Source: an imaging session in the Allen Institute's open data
# Somatostatin cells that follow the eyes and the feet

Five inhibitory neurons lay within about a third of a millimetre of one another in the anteromedial visual area of one mouse. One fired when the eye jumped in one direction, but not when it jumped in the other. A second fired as the mouse broke into a run. A third waited until the run was more than a second old. A fourth answered changes of picture on the screen, and lost nine tenths of that response within the hour. The fifth did little until a film was played.

All five belonged to one genetically defined class, the somatostatin (Sst) interneurons. These cells are often pictured as pooling the activity around them and returning a common blanket of inhibition. Here, neighbours carried sharply different messages, and several of those messages concerned what the animal itself was doing.

## The cells and the experiment

Sst cells mainly inhibit the dendrites of pyramidal neurons. Other work has shown that local pyramidal cells excite them through synapses that strengthen with repeated use, and that interneurons containing vasoactive intestinal peptide (VIP) inhibit them. When an Sst cell fires, it therefore helps decide which inputs a pyramidal cell can listen to.

Twenty Sst cells, a sample that favours active ones, were imaged together for 75 minutes with the calcium indicator GCaMP6f, in a seven-month-old male mouse at the Allen Institute. Ten were in primary visual cortex (V1), five at 145 µm and five at 260 µm deep. The rest were in higher visual areas, 210 to 265 µm deep: four lateromedial (LM), one anterolateral (AL) and five anteromedial (AM). Responses are given as a percentage of resting brightness. That brightness includes much background light, so the percentages are best compared within a cell.

The head-fixed mouse had been trained to lick for water when a flashing picture changed. Each flash lasted a quarter of a second and was followed by half a second of grey, and about 4% of flashes were left out. On this day six of the eight pictures were new and two were familiar. Five minutes of grey screen came before and after the hour of pictures, and ten showings of a 30-second film ended the session.

The mouse gave up almost at once. After five changes that came with free water, it caught 5 of the remaining 342. It earned its last reward in the fifth minute and made 84% of its task licks in the first ten minutes. It was far from drowsy, however. It ran for 48% of the hour, in bouts of about six seconds that grew faster as time passed, giving 194 clean starts over the session. It also made 624 measurable horizontal saccades, the quick jumps of the eye. The session thus says little about decisions and a good deal about movement.

## Pictures drove V1 and LM, while movement drove three AM cells

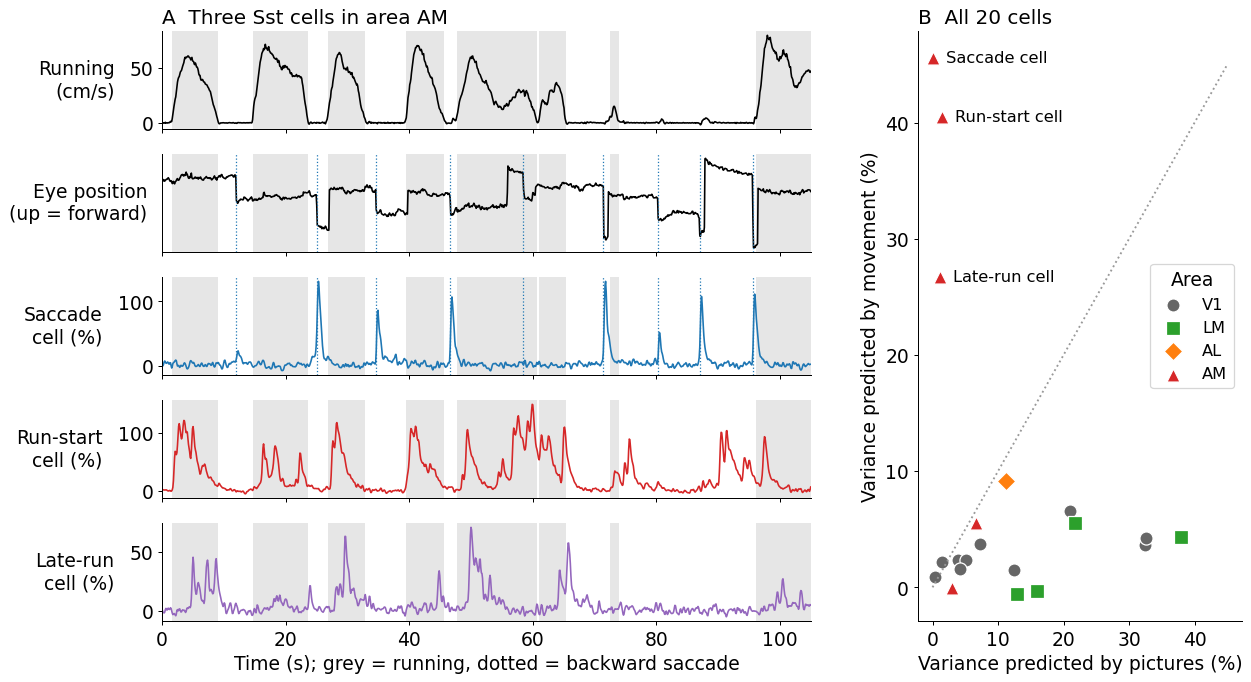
Fourteen of the 20 cells were excited by at least one picture. Four dipped at picture onset, one barely reacted, and one was nearly silent after the first minutes. In V1 and LM, the pictures predicted a median of 13% of a cell's moment-to-moment variance on held-out stretches of the task, and up to 38%. Running and saccades together predicted a median of 2%, and never more than 7%.

Three of the five AM cells reversed this order (panel B). Movement predicted 27%, 41% and 46% of their variance, and the pictures less than 2%. General arousal is a poor substitute, since pupil size alone predicted at most 11%. Sideways motion of the brain predicted at most 3%. The three cells also fired at different moments (panel A), which a shared artefact would not produce.

AM belongs to the dorsal group of visual areas, which is associated with space and action, so stronger movement-related input there is plausible. Five cells in one field cannot establish a difference between areas. They do show that an Sst cell in visual cortex can follow movement far more closely than it follows the pictures.

## One AM cell reported saccades in a single direction

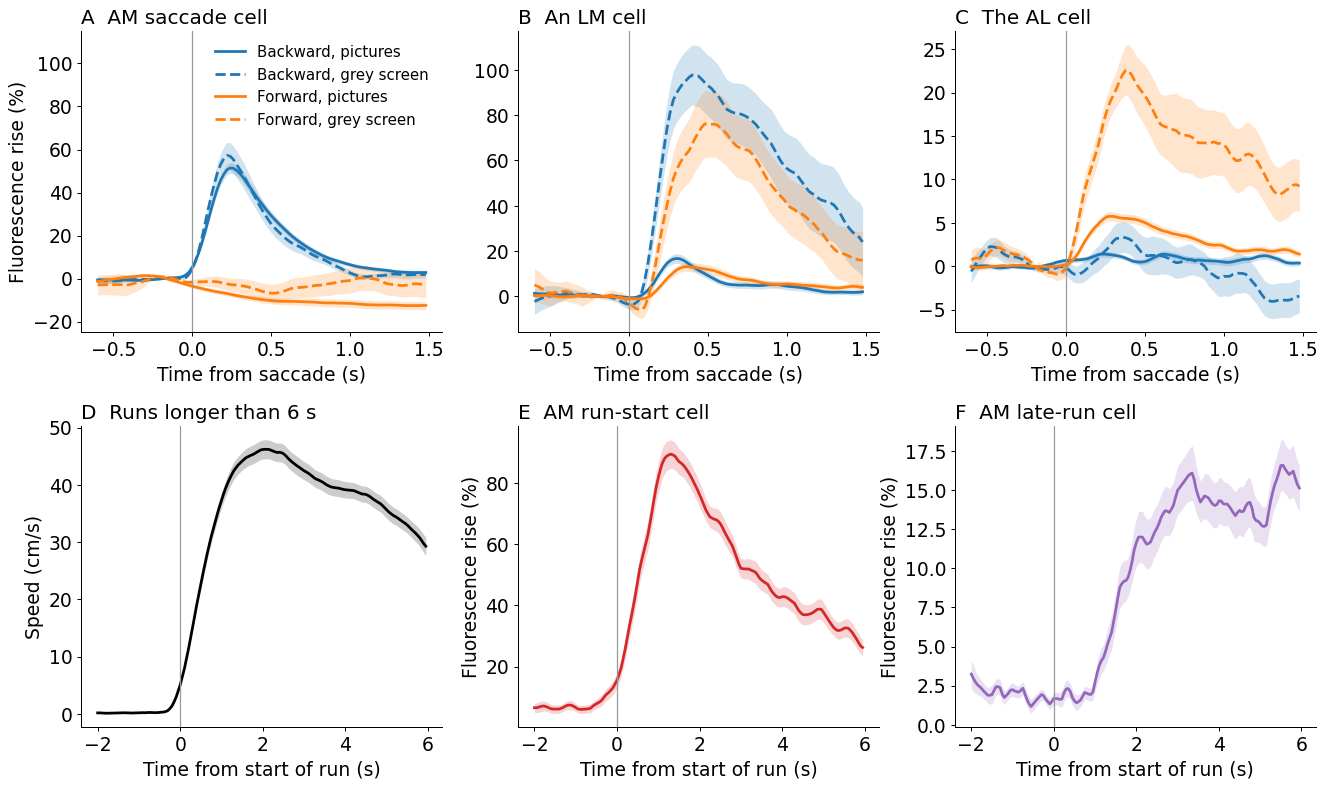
Saccades went two ways, here called forward and backward. Forward saccades were larger and accompanied 61% of running starts. They were probably toward the nose, although that is inferred from their size and was not calibrated.

The AM saccade cell brightened by more than 15% after 243 of 335 backward saccades, and after none of 289 forward ones (panel A). At random moments such a rise occurred 3.5% of the time. The relation also held in reverse: 76% of the cell's large calcium transients peaked within 0.6 seconds after a backward saccade, against 4% expected by chance. The signal reached half its height 0.10 seconds after the eye moved and peaked at 0.22 seconds. Responses were larger after larger saccades, and when the eye landed further back.

The cell needed neither pictures nor locomotion. Its mean response was 45% during the task, 48% on the blank grey screen and 48% when the mouse stood still. The surrounding tissue changed by only about an eighth as much, and the brain shifted sideways by less than a micrometre on average. The response was not fixed, though. It was weaker when the saccade fell during a picture than between pictures (34% against 54%). It was only 17% for the 21 backward saccades made during the film, and 12% for the 25 made while running.

Two cells elsewhere had strong saccade responses of other kinds (panels B and C). An LM cell answered both directions, about a tenth of a second later than the AM cell, and about six times more strongly on the grey screen than during the task. The AL cell preferred forward saccades and was also stronger on grey, 19% against 5%.

In mouse V1, a non-visual input from the pulvinar nucleus of the thalamus signals saccade direction (Miura and Scanziani, 2022). A large survey found saccade responses in 22% of Sst cells, the highest rate among the cell lines examined. Across cell types, such responses were commoner in dorsal areas including AM and mostly favoured saccades away from the nose (King and colleagues, 2023). The AM cell fits that picture and shows how nearly exclusive such a signal can be. A reasonable guess is that it receives a copy of the eye movement command and briefly inhibits dendrites as the image sweeps across the retina. The mouse was never in darkness, however, so the moving image of the screen's edge remains a possible trigger for all three cells.

## Two AM cells marked the start and the continuation of a run

The run-start cell rose by more than 20% at 89% of the 174 clean starts during the task. In long runs it climbed along with speed and peaked at about 90% after 1.3 seconds (panels D and E). By four to six seconds it had fallen to 40% of that peak, while the mouse still held three quarters of its top speed. The saccades that often accompany a start were not the cause. Starts without a forward saccade raised the cell by 56%, whereas forward saccades without a run did almost nothing.

The late-run cell, roughly 80 µm away, stayed flat for the whole first second (panel F). It joined about three quarters of long runs, reaching half its height at about 1.9 seconds and firing in bursts until the mouse stopped. Running thus recruited one inhibitory cell and then another. The delay could come from a slow neuromodulator, or from inhibition that lifts once the start is over. Both are guesses.

Neither cell needed pictures to fire, and each flash briefly lowered both. On the grey screen after the task, the late-run cell remained tied to running, averaging 20% while the mouse ran and 6% while it stood. The run-start cell largely lost that tie. Its rise at the dozen or so starts on grey was 20%, against 59% in the preceding ten minutes. Yet it had not fallen quiet. Its average during running slipped only from 37% to 31%, while its average at rest climbed from 6% to 22%. It was thus no pure motor signal. It also followed the film, and responded weakly to starts in the first ten minutes of the task.

In V1, locomotion is known to excite Sst cells when the screen is lit, even with plain grey, but not in darkness (Pakan and colleagues, 2016; Dipoppa and colleagues, 2018). Both AM cells could therefore still depend on light.

## An AM cell's response to change faded within the hour

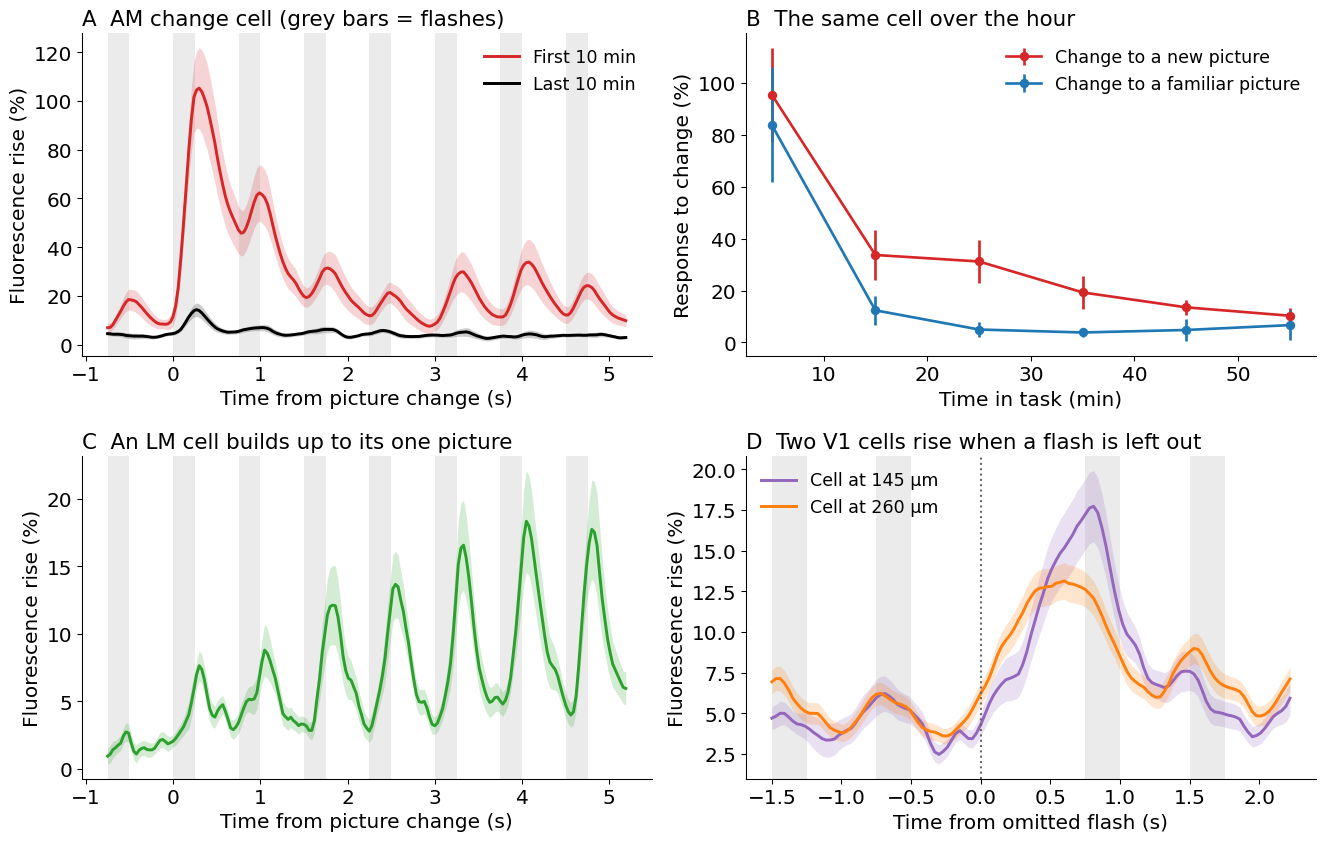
A fourth AM cell responded mainly to the first flash of a different picture. Across all 347 changes it rose by an average of 29%, against 3% for the sixth to ninth flashes of the same picture. It was selective, however. Three of the eight pictures barely drove it, and only about a third of changes raised it by more than 15%.

In the first ten minutes its change response averaged 93%. That fell to 29% in the next ten minutes and to 9% in the last ten (panels A and B). Its small response to repeats shrank as well.

The cell did not simply slip out of focus. Its resting brightness held up, and the saccade cell in the same field responded more strongly late than early. Running enhanced the change response, yet the decline was just as clear among changes seen while running. Licking was not required, since early changes with no lick still gave 71%.

Novelty cannot be the whole explanation, because the two familiar pictures initially drove the cell almost as well as the new ones, 84% against 96%. It may have prolonged the response, since after the first ten minutes new pictures still gave 19% and familiar ones 5%. The steepest fall came within a few minutes of the last reward. The cell may weight a change by how much it matters to the animal, or it may simply be a visual cell that adapts over both seconds and minutes. Habituation and loss of engagement ran together here and cannot be separated.

The other picture-driven cells changed less consistently. Across all 14, responses in the last twenty minutes were a median of 74% of those in the first twenty, and a few grew. In V1, drifting focus may have contributed.

## Repetition weakened some cells, strengthened others and held two down

Over a few seconds, Sst cells adapted in both directions. Four of the 14 picture-driven cells weakened reliably between the first flash and the sixth to ninth. Besides the change cell, one V1 and two LM cells kept 55 to 69% of their first response. Leftover calcium exaggerates this somewhat, as their absolute peaks fell by only 13 to 22%. Seven cells showed no clear change.

Three cells, two in LM and one in V1, more than doubled their response. Each was narrowly tuned, with just one picture giving more than half its best onset response, and in each case that picture was new. The cell in panel C took about four seconds to reach full strength. These cells presumably supplied little inhibition when their picture first appeared and more once it had persisted. Strengthening excitatory synapses could contribute, as could the waning of inhibition recruited by the change. A similar mixture of weakening and strengthening Sst cells has been described in V1 during sustained stimulation (Heintz and colleagues, 2022).

Two V1 cells were instead held down by the flashes and rose when one was omitted (panel D). Over 186 omissions they averaged 14% and 13%, against 3% and 4% at the same point in an ordinary cycle, whether the mouse ran or stood. Most of each average came from bursts on about a quarter of omissions. Such ramps are better known from VIP cells viewing familiar pictures (Garrett and colleagues, 2020).

The ramps need not signal a violated expectation. The more superficial cell also fired in bursts during the long grey periods, averaging the same 14 to 15%, so release from picture-driven inhibition would be enough to explain it. The deeper cell overshot its grey-screen level of 3 to 9%, which leaves room for a rebound or a timing signal.

## Some of the effect of running was an effect of gaze

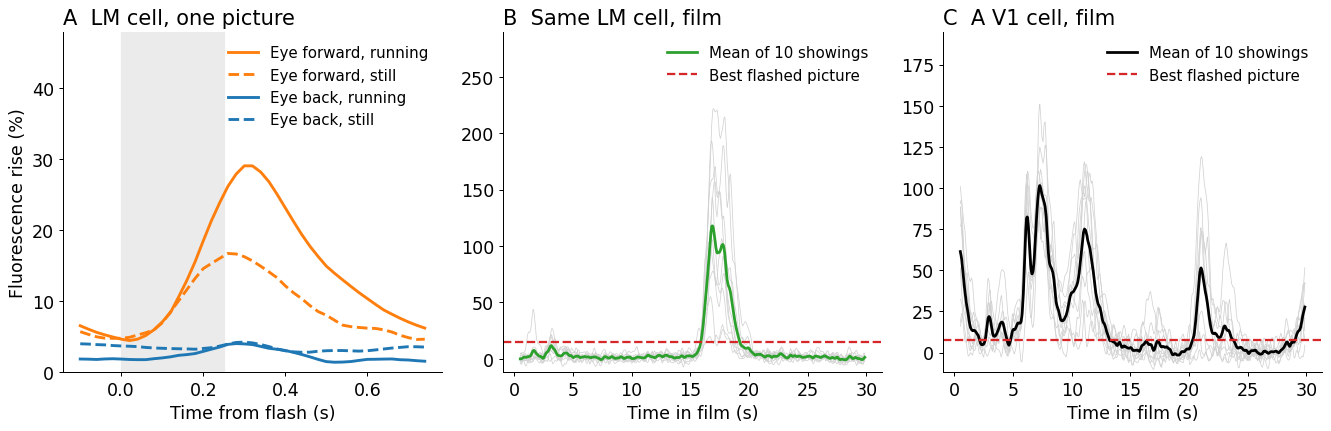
Picture responses were a median of 1.6 times larger during running, rising in 11 of the 14 cells and falling in three. But the eye also sat further forward during running, which moves the picture on the retina.

One LM cell seemed to gain about fourfold from running. Its response to its preferred picture was in fact 17% with the eye forward and 1% with the eye back (panel A). With the eye back, even running produced only 2%. With the eye forward, the cell gave 11% in a stationary mouse. A V1 cell had the opposite preference, 19% with the eye back and 7% with it forward. In all, seven of the 14 cells depended clearly on horizontal eye position.

Running still had an effect of its own. With gaze, pupil size and elapsed time accounted for, it enhanced about half of the cells and suppressed two. The simplest account of the gaze effect is that these cells respond to particular features in a limited part of the scene, so that a small eye movement carries a feature into or out of view.

## The film woke cells that the pictures barely touched

Thirteen cells followed the film reliably, with an average correlation above 0.3 between showings. In six, the best moment of the film evoked 4 to 14 times the signal of the best flashed picture. The V1 cell in panel C reached 8% for pictures and about 100% for the film. The AL cell went from 7% to 89%, and the otherwise quiet fifth AM cell from 5% to about 25%. The mouse ran less during the film than during the task, so locomotion is an unlikely cause.

Two LM cells were strikingly sparse. Each had a single large response in the whole film, lasting one to two seconds, and the two responses came ten seconds apart. One cell repeated its time course with a correlation of 0.98, and the other is shown in panel B.

The film offers motion, many more scenes and longer stimulation, during which both calcium and synaptic strengthening can accumulate. Any of these could explain the difference. Either way, weak responses to eight flashed pictures did not mean that a cell was weakly visual.

## Preferences were stable, and neighbours did not share them

Although response sizes drifted, picture preferences mostly held. The profile across the eight pictures correlated at a median of 0.95 between the two halves of the hour, and at 0.98 or more in all four LM cells. Ten of the 14 cells kept the same favourite.

Familiarity did not organise these preferences in any clear way. Sst cells in V1 are known to grow more active as a stimulus becomes familiar over days (Hayden and colleagues, 2021). Here 11 of the 14 cells preferred a new picture, about what six new pictures out of eight would give by chance. The other three, all in V1, preferred the same familiar picture, which could reflect its content as easily as its history.

Proximity predicted almost nothing. Cells in the same field had unrelated picture preferences, with a mean correlation near zero. Their fluctuations beyond those explained by pictures and behaviour correlated at only 0.02, the same as for cells in different areas, with no trend over separations of about 40 to 330 µm. The exception was a group of five picture-driven V1 cells, which contained the six most strongly correlated pairs (0.22 to 0.41) and spanned both depths. They were distinct cells at different positions, and probably shared a source of excitation.

## What this suggests

In this mouse, Sst cells carried many separately timed signals. Part of that variety may be built in, because fine molecular subtypes of interneuron are known to differ in their relation to behavioural state (Bugeon and colleagues, 2022). Part may come from each cell drawing on a select set of inputs. Neither subtypes nor connections were measured here, and several of the roles described rest on one cell each, however many times that cell repeated its behaviour. The session does show that one small patch of higher visual cortex can hold different inhibitory cells that follow an eye movement, the start of a run, its continuation and a change in the scene.

